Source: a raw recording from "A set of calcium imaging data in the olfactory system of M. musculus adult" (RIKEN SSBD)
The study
In vivo two-photon GCaMP imaging of the adult mouse olfactory system, from sensory neurons to mitral/tufted cells, comparing activity during nasal airflow and during odors at several dilutions.

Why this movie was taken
It is one recording of many, not selected for what it shows. A living, tracheotomized mouse receives artificial sniffing (one cycle per 0.6 s, inferred) and ethyl hexanoate 1:100 (inferred from the file label) for 12 s. Onset at about 55 s is inferred from other sampled trials, which would put the end near 67 s; no stimulus or breathing trace exists. GCaMP3 reports calcium in mitral/tufted cells, inferred to be dendrites in glomeruli. Both panels show the same 453 x 24 µm strip, 0.66 µm per pixel. Top: fluorescence (gray). Bottom: dF/F against the 48-53 s mean; black no change, red +30%, yellow +80%, white +150% or more, blue -25%, cyan -50%. There are 272 frames, 0.103 s apart, each averaging 3 scans, covering 48.0-75.8 s of an 81 s recording. Blurring and averaging limit fine detail; motion and bleaching are uncorrected.

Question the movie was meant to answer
Does mitral/tufted cell fluorescence change around the odor exposure and, if so, where, when and in which direction?

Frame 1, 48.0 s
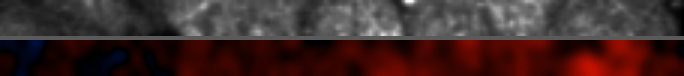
These are mitral and tufted cells, the olfactory bulb's output neurons, probably seen as apical dendrites branching inside glomeruli. The mottled fluorescence gathers into roughly four patches, each about 60-90 µm wide and separated by darker gaps, which fits neighbouring glomeruli; a dimmer stretch at one end holds less clear structure.

From other work, each glomerulus collects axons of sensory neurons expressing one odorant receptor. Their glutamate depolarizes the tufts directly and through external tufted cells, while periglomerular and short-axon cells inhibit them. Calcium entering with this activity brightens GCaMP3. Airflow alone can drive some sensory neurons mechanically, so the artificial sniffs may keep this circuit active without odor. Ethyl hexanoate will test whether each glomerulus is excited, suppressed or left unchanged.

Now, about 7 s before the inferred odor onset, the tufts are not uniformly at rest. Calcium signal sits about 5-15% above its 48-53 s mean across the four patches, reaching about +25% in part of the glomerulus farthest from the dim end, which itself is at its mean. This could be one phase of sniff-driven activity, spontaneous firing, or the start of a slow decline; one frame cannot separate these, and uncorrected motion or bleaching could contribute.

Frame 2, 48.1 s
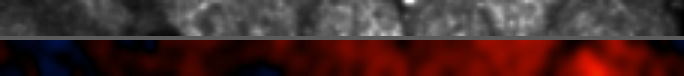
The tufts may be gaining a little calcium in the third patch, the inner of the two farthest from the dim end, but one 0.1 s step is too short to call this a response. Its outer part gains most, from about +10% to +17%, while its inner part edges up to about +11%. The outermost glomerulus averages an unchanged +15%, though its brightest spot reaches slightly above +30%. The glomerulus nearest the dim end stays close to its mean, and the dim end is at its own.

With odor still about 7 s away, sniff-locked airflow drive or spontaneous synaptic input is the likelier source. The interval covers about one sixth of a 0.6 s cycle, so a rising sniff phase would fit, though only repetition at that period would show it. Bleaching alone would not produce a rise; slight tissue motion or noise still could. The unevenness hints that glomeruli differ in baseline drive, as expected if their sensory inputs differ.

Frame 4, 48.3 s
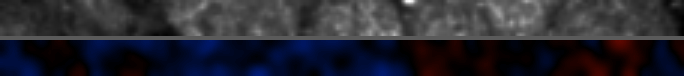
Calcium in the mitral/tufted dendrites appears to be falling together across all four glomeruli, before any odor is expected. The signal weakens by 48.2 s and drops further by 48.3 s. The two glomeruli nearest the dim end dip slightly below their mean, and the next returns close to its mean. The outermost falls most in its brightest patch but keeps small areas modestly above it. The dim end shows no consistent drop.

A fall this fast argues against bleaching as its main cause. It probably reflects reduced excitatory input or growing periglomerular inhibition, with pumps clearing calcium and GCaMP3 releasing it. The shared timing suggests a common drive, such as the falling phase of an airflow-driven sniff cycle; 0.2 s is about a third of that cycle. The dendritic texture stays in place, so sideways movement is unlikely, but a small focus shift could also dim the glomeruli together. Recurrence every 0.6 s would favor sniff coupling.

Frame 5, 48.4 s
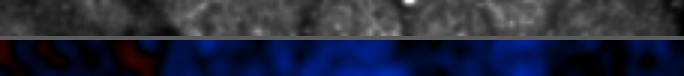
The calcium fall has now reached the two outer glomeruli. The mitral/tufted tufts there lose the slight excess they held at 48.3 s: the inner one drops below its mean, while the outermost settles near or just under its own. The two glomeruli nearer the dim end stay low, and the second from that end deepens to perhaps 10-15% below. The dim end itself keeps small spots slightly above its mean.

High at 48.0-48.1 s and low by 48.4 s is about half of a 0.6 s cycle, so a trough between airflow-driven bursts of excitation fits better than before, though one half-swing is not a rhythm. Because the reference averages over several sniffs, a below-mean value need not mean active inhibition. The outer tufts' later crossing could reflect a different sniff phase or simply their higher start. GCaMP3 usually releases calcium slowly, so a fall this quick keeps a breathing-linked focus shift possible; the dim end's different behaviour argues only against uniform dimming.

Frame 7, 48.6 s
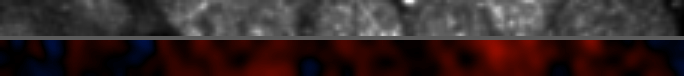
Calcium in the mitral/tufted tufts is rising again in all four glomeruli, completing the first high-low-high swing, still about 6 s before the expected odor. The glomerulus nearest the dim end turns first, with patches just above its mean by 48.5 s, while the outermost is still sinking slightly. By 48.6 s all are modestly above their means: the outer part of the third patch leads at about +10%, with spots near +18%, its inner part reaches only about +4%, and the outermost glomerulus has recovered only partly. The dim end stays mixed.

Peaks about 0.5-0.6 s apart fit the inferred sniff cycle. Probably each airflow pulse drives sensory axons, whose glutamate reopens calcium entry in the tufts before inhibition and clearance lower it. The outermost fell and recovers slightly late, but differences of a few percent over one swing are within noise, so a later sniff phase is not established. One cycle is not yet a rhythm, and the mouse's own tracheal breathing could shift focus at a similar rate.

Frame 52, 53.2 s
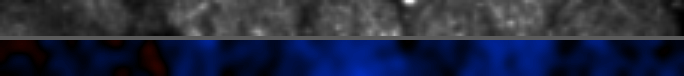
Before odor is expected, the mitral/tufted tufts are still cycling with the artificial sniffs. A rhythm of 0.60 s has persisted through the interval, and in the latest cycle most glomeruli go from 5-10% below their means to about 5-10% above and back. The glomerulus nearest the dim end leads the others by about 0.05 s; its neighbour, the outer third patch and the outermost rise almost together. The steady period supports airflow-driven sensory glutamate, with slightly different response timing between glomeruli.

The third patch probably holds two glomeruli, because its halves behave differently. The outer part swings by about 20% from trough to peak with each sniff. The inner part barely follows the sniff, by about 6%, trailing its neighbours by roughly 0.1 s. Instead it wanders over seconds, from about +12% near 49.4 s to 15% below its mean at 50.4 s, and it sits 5-10% low through this cycle. These tufts probably receive weak airflow input, so spontaneous network activity, slow changes in tonic inhibition or centrifugal input may dominate their calcium. That independence from adjacent tufts fits poorly with a uniform focus shift.

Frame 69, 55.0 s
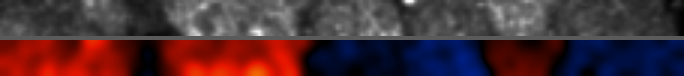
The mitral/tufted tufts in the glomerulus nearest the dim end have probably begun responding to ethyl hexanoate. Their calcium jumps from near its mean at 54.9 s to about +25% at 55.0 s, with patches near +45%, and the dim end rises to about +20%. One sniff cycle earlier, at the same phase, this glomerulus was about 8% below its mean, so airflow alone is a poor explanation. The outer third patch has probably joined them: its +9% is no higher than an airflow peak, but at this phase its tufts should be in their trough, about 12% below the mean. The gap between the two first regions does not brighten, arguing against a focus shift. Probably sensory neurons whose receptors bind the ester are releasing glutamate here, directly or via external tufted cells. The dim end, nearly flat during airflow, therefore seems to contain responsive dendrites too.

The second glomerulus, the inner third patch and the outermost show no clear odor effect yet. The inner third patch has stayed about 4-14% below its mean, still with little consistent sniff rhythm. Later frames must show whether the response lasts.

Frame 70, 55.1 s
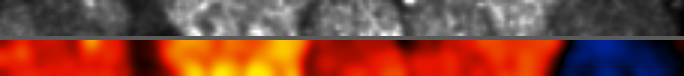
The odor response has probably recruited more mitral/tufted tufts within 0.1 s. Calcium in the glomerulus nearest the dim end climbs on to roughly +55%, up to +80% in places. Its neighbour goes from slightly below its mean to about +25%, twice its largest airflow peak, so odor drive has reached it. Both parts of the third patch rise further, the outer to about +40%. The inner part is most telling: airflow sniffs barely moved it, but now it jumps from about 9% below its mean to about +27%. Ethyl hexanoate has probably added sensory glutamate that airflow alone did not supply there.

The dim end gains about another 10%, while the outermost glomerulus slips to about 9% below its mean. That could be its usual sniff trough, missing receptor input or lateral inhibition. These contrasts, with little change in the gap, argue against a focus shift. The staggered onset may reflect differences in receptor sensitivity or sniff phase; one sniff cannot show whether it will repeat.

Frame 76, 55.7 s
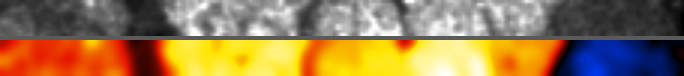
Ethyl hexanoate is now driving mitral/tufted tufts over a second sniff, so this is a repeating odor response. The dim end peaks at 55.1 s, nearly returns to its mean by 55.5 s, then reaches roughly +40% at 55.7 s. The glomerulus beside it peaks near 55.2 s, sags, then rebounds higher, to about +90-100%. The next one and the outer part of the third patch also rise, dip and recover, each inhalation probably delivering a new glutamate pulse.

The inner part of the third patch behaves differently: it climbs past +100% by 55.4 s, hardly falls between sniffs, and exceeds about +120%. Tufts that airflow barely modulated are now the most strongly excited. Prolonged sensory input or external tufted drive may bridge the sniffs; slow GCaMP3 unbinding could help.

The outermost glomerulus stays about 10-15% below its mean all cycle, deepening slightly. It has missed its airflow peak and lies at or just below its usual sniff trough, so its sensory input may have fallen, or periglomerular or short-axon cells may be inhibiting it laterally; sniff phase alone no longer explains it.

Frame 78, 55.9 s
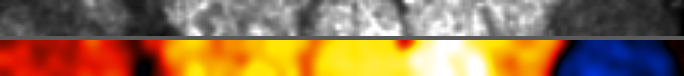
The odor-driven tufts are now moving through the second sniff out of step. Mitral/tufted calcium in the dim end is already falling, from roughly +40% at 55.7 s to about +27% at 55.9 s. The glomerulus beside it follows, slipping from about +90-100% to roughly +70%, mostly in the last 0.1 s. Its neighbour edges up and holds near +80-90%, while the outer part of the third patch gains slightly by 55.8 s, then levels off.

The inner part still builds, averaging nearly +140% with some areas at or above +150%. Each sniff probably adds glutamate before calcium from the last has cleared; persistent external tufted drive would look similar, and GCaMP3's slow decay could exaggerate the build-up.

The regions that rose earliest also decline earliest, supporting different response phases, perhaps set by receptor sensitivity or the timing of local inhibition. Opposite simultaneous changes argue against a focus shift. The outermost glomerulus stays about 12% below its mean, so its suppression persists while its neighbours are strongly active.

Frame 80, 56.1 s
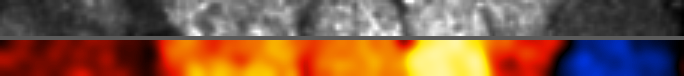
The odor-driven tufts are now in the trough after their second sniff, as glutamate release probably wanes, local inhibition builds and calcium is cleared. The dim end sinks to roughly +15%. The glomerulus beside it falls to about +50% by 56.0 s and then levels off, with small areas recovering, while its neighbour and the outer part of the third patch keep falling, to about +55% and +30%. This order fits the response phases suggested earlier; the first to level off may be nearest its next sniff-driven rise, though 0.1 s cannot confirm that.

The inner part of the third patch drops from near +140% to about +110%, so its excitation is sniff-modulated after all, riding on a high sustained level.

The outermost glomerulus stays about 13-15% below its mean. Its suppression does not lift as its neighbours ebb, suggesting slow, lasting inhibition or lost sensory drive, although slow GCaMP3 kinetics could hide brief relief. That steadiness also argues against uniform dimming from a focus shift.

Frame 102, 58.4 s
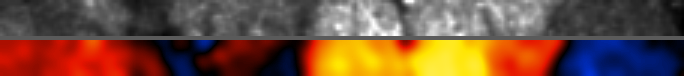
The mitral/tufted tufts nearest the dim end have largely lost their response, although ethyl hexanoate is probably still present. They lost it sniff by sniff: successive peaks fall from about +90% through +65% and +39% to +19% at 58.05 s, and calcium is back near its mean by 58.4 s. The other odor-excited glomeruli keep responding, so odor ending, bleaching or a general focus shift explains this poorly. Adaptation of this glomerulus's sensory neurons, sensory-axon conduction failure at high odor concentration, or growing presynaptic or lateral inhibition could do it. Elsewhere, bulb responses weakened by prolonged odor were traced mainly to the sensory neurons, because stimulating their axons still excited the glomeruli [PMC4585128].

The dim end holds steady, peaking at about +42-49% with each sniff. Its neighbour beyond the silenced glomerulus declines slowly, still peaking near +70%. The inner third patch now falls from about +95% to +48% within 0.3 s before rebuilding, so its sustained component has weakened; slow GCaMP3 decay alone probably did not create the earlier plateau.

The outermost glomerulus stays about 12-15% below its mean throughout the sniff, its airflow rhythm almost gone, consistent with lasting inhibition or lost sensory drive.

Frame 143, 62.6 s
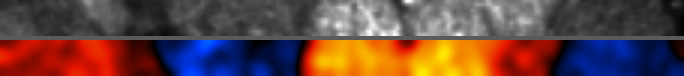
The mitral/tufted tufts nearest the dim end have gone from silenced to suppressed while ethyl hexanoate is probably still present. Their sniff peaks pass below the mean near 59 s, and calcium now stays about 12% below it, up to 25% in the part nearest the dim end, with almost no sniff modulation. So the airflow response is lost too. Adaptation of the sensory neurons could do this alone, because odor and airflow share a channel: neurons lacking CNGA2 lose mechanosensitivity [PMC4179545]. Axons that no longer fire, presynaptic inhibition or steady lateral inhibition remain possible. Bleaching or focus drift fits poorly, because neighbours remain well above their means.

The inner third patch weakens further, peaking near +65% and falling to about +30%, so its early plateau has become a smaller, sniff-locked response. The outer part now nearly returns to its mean between peaks of about +36%. The dim end still reaches about +45% and rises first, with the inner third patch about 0.2 s behind, so distinct phases persist. The outermost glomerulus remains suppressed by about 12%.

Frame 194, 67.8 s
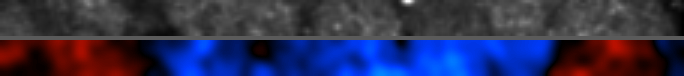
Ethyl hexanoate's excitation has ended in most mitral/tufted tufts, close to the inferred odor offset. The dim end's last pulse peaks at 66.6 s. In the neighbour beyond the silenced glomerulus and both parts of the third patch, whose pulses had shrunk to about +30-50%, calcium is near its mean by 67.2 s and sinks over about 0.4 s to roughly 20-25% below, with almost no sniff-driven rise over the next cycle. For most of these tufts that is deeper than their airflow troughs before odor, so more than the sniff-driven part has gone. Simple odor removal should restore airflow responses, so these circuits are probably left refractory by adapted sensory neurons, presynaptic inhibition or mitral/tufted afterhyperpolarization.

The outermost glomerulus does the reverse: it leaves suppression, reaches about +10% at 67.3 s, sags to its mean by 67.6 s and rises again by 67.8 s, suggesting that airflow drive has returned. Release as its neighbours quieten favors lateral inhibition, though removal of an odor that blocked its receptors would look similar.

The glomerulus nearest the dim end remains about 13% below its mean, while the dim end stays about 10% high with little modulation. These opposite outcomes argue against bleaching or a uniform focus shift as the main cause.

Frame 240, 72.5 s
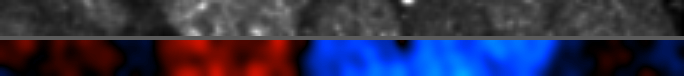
The mitral/tufted tufts in the glomerulus nearest the dim end, the first to fall silent during ethyl hexanoate, have recovered their sniff response. Suppressed at 67.8 s, they regain small sniff-paced rises from about 70.8 s, each peak higher than the last: about +2% at 71.4 s, +10% at 72.0 s, and from the mean at 72.3 s to about +15% at 72.5 s. Whatever blocked their airflow drive was reversible, so damage or bleaching is unlikely.

Their neighbour and both parts of the third patch remain about 23-30% below their means, deeper and more uniform than before. The inner part shows no sniff rhythm; the other two keep only a weak one. These tufts stayed excited longest, so longer-adapted sensory neurons, lasting presynaptic inhibition or afterhyperpolarization could explain their later recovery.

The outermost glomerulus kept cycling, with peaks near +15% around 69 s, and now swings weakly near or just below its mean. These peaks stay within its pre-odor range, so returned airflow drive explains them without a special rebound. The dim end settles to roughly +5% with slight modulation. Its return, and the outermost's, close to the mean make bleaching a poor explanation for the deep deficits between them.

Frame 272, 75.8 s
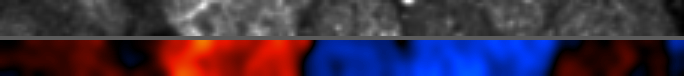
Sniff-driven activity is returning to the mitral/tufted tufts glomerulus by glomerulus. The glomerulus nearest the dim end now overshoots: its sniff peaks climb from about +18% at 72.6 s to +45% at 75.6 s, and its latest trough, near +28%, exceeds its pre-odor airflow peak. Post-inhibitory rebound or reduced lateral inhibition from quiet neighbours could raise it. Alternatively, lingering ethyl hexanoate, now diluted below a level that silences its sensory axons, may be exciting it; its early odor response and early silencing fit high sensitivity, but are not proof.

Its neighbour has regained modulation, climbing from about -22% at 75.4 s to -8% at 75.7 s. It follows in the pre-odor order, but about 0.1 s behind rather than 0.05 s, as expected if the overshooting glomerulus now receives stronger input and fires earlier. The outer third patch cycles weakly below its mean, while the inner part, formerly the most excited, stays about 22-28% low with no clear rhythm. Prior activation may therefore prolong recovery. Bleaching is unlikely to explain much of these deficits, since the dim end and the gap beside it are within about 5% of their means. The outermost glomerulus reaches about +8%, within its airflow range.

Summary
Mitral and tufted cells read sensory input within glomeruli, where sensory-axon glutamate excites their dendrites and local interneurons restrain them. Before odor (48-54.9 s), their calcium mostly cycled by 10-20% from trough to peak with a period of 0.60 s, probably driven by airflow. The inner third patch followed the sniffs only weakly and drifted over seconds instead.

From 55.0 s, most tufts were excited, the dim end, the glomerulus beside it and the outer third patch first. The inner third patch reached nearly +140% by 55.9 s, while the outermost glomerulus fell to about 12-15% below its mean and lost its rhythm. Glomeruli then diverged. The one beside the dim end lost its response over about five sniffs, was near its mean by 58.4 s and suppressed by 62.6 s; its neighbour and the third patch weakened gradually; the dim end pulsed at constant strength until 66.6 s.

Excitation then ended. The strongly excited tufts beyond the silenced glomerulus sank 20-30% below their means and stayed low, the outermost regained airflow-like cycling at 67.3 s, and the early-silenced glomerulus recovered from about 71 s and overshot to +45% by 75.6 s. Adaptation, presynaptic or lateral inhibition, and afterhyperpolarization remain candidate causes.

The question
Yes, fluorescence changes around the exposure, in both directions. Increases start at 55.0-55.1 s in the dim end and all glomeruli but the outermost, which decreases. By 58.4 s one excited glomerulus has returned near its mean, and by 62.6 s it is below. The dim end gives 20 sniff-paced pulses, peaking from 55.1 to 66.6 s, matching a 12 s exposure. Lasting decreases and one overshoot follow (67.8-75.8 s).

The movie answers where, when and in which direction clearly, but attribution to odor only partly: timing is inferred and there is no blank. Three further trials of this field show the same onset, silencing, suppression and after-effects, so the sequence is not a one-off. Opposite changes in neighbours argue against focus shift. Bleaching cannot explain the late deficits well, because the dim end, the outermost glomerulus and a gap all end near their means.

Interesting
1. The glomerulus beside the dim end responds at once, loses even its airflow rhythm, then overshoots. Its sensory neurons may be so sensitive that strong odor stops them or their axons firing, with dilute residual odor re-exciting them. Inhibition is a rival: in other mice, more sensitive glomeruli lose more of their output at high concentrations, which a model attributes to inhibition between glomeruli [PMC11908152]. The sequence is clear, the mechanism speculative. Test: a dilution series while imaging sensory-axon calcium and glutamate release; lower concentrations should prevent silencing.

2. The inner third patch barely follows airflow sniffs yet becomes the most strongly excited, and it recovers least. Its sensory neurons may sense the ester well but airflow poorly. I am sure of the contrast, less of the cause, since local inhibition could also mask an airflow input. Test: vary airflow without odor while imaging its sensory axons, and block GABA receptors locally.

3. The outermost glomerulus is suppressed during odor in all four trials and resumes cycling at offset. The fall takes it only to, or just below, its usual sniff trough, so loss of airflow drive could explain most of it, through odor inhibition of its receptors or lateral inhibition. The suppression is clear; a rebound is not, because here calcium stays within its pre-odor range, though it exceeds it clearly in another trial. Test: add blanks, image its sensory axons, and silence periglomerular or short-axon cells; receptor inhibition should survive that silencing.

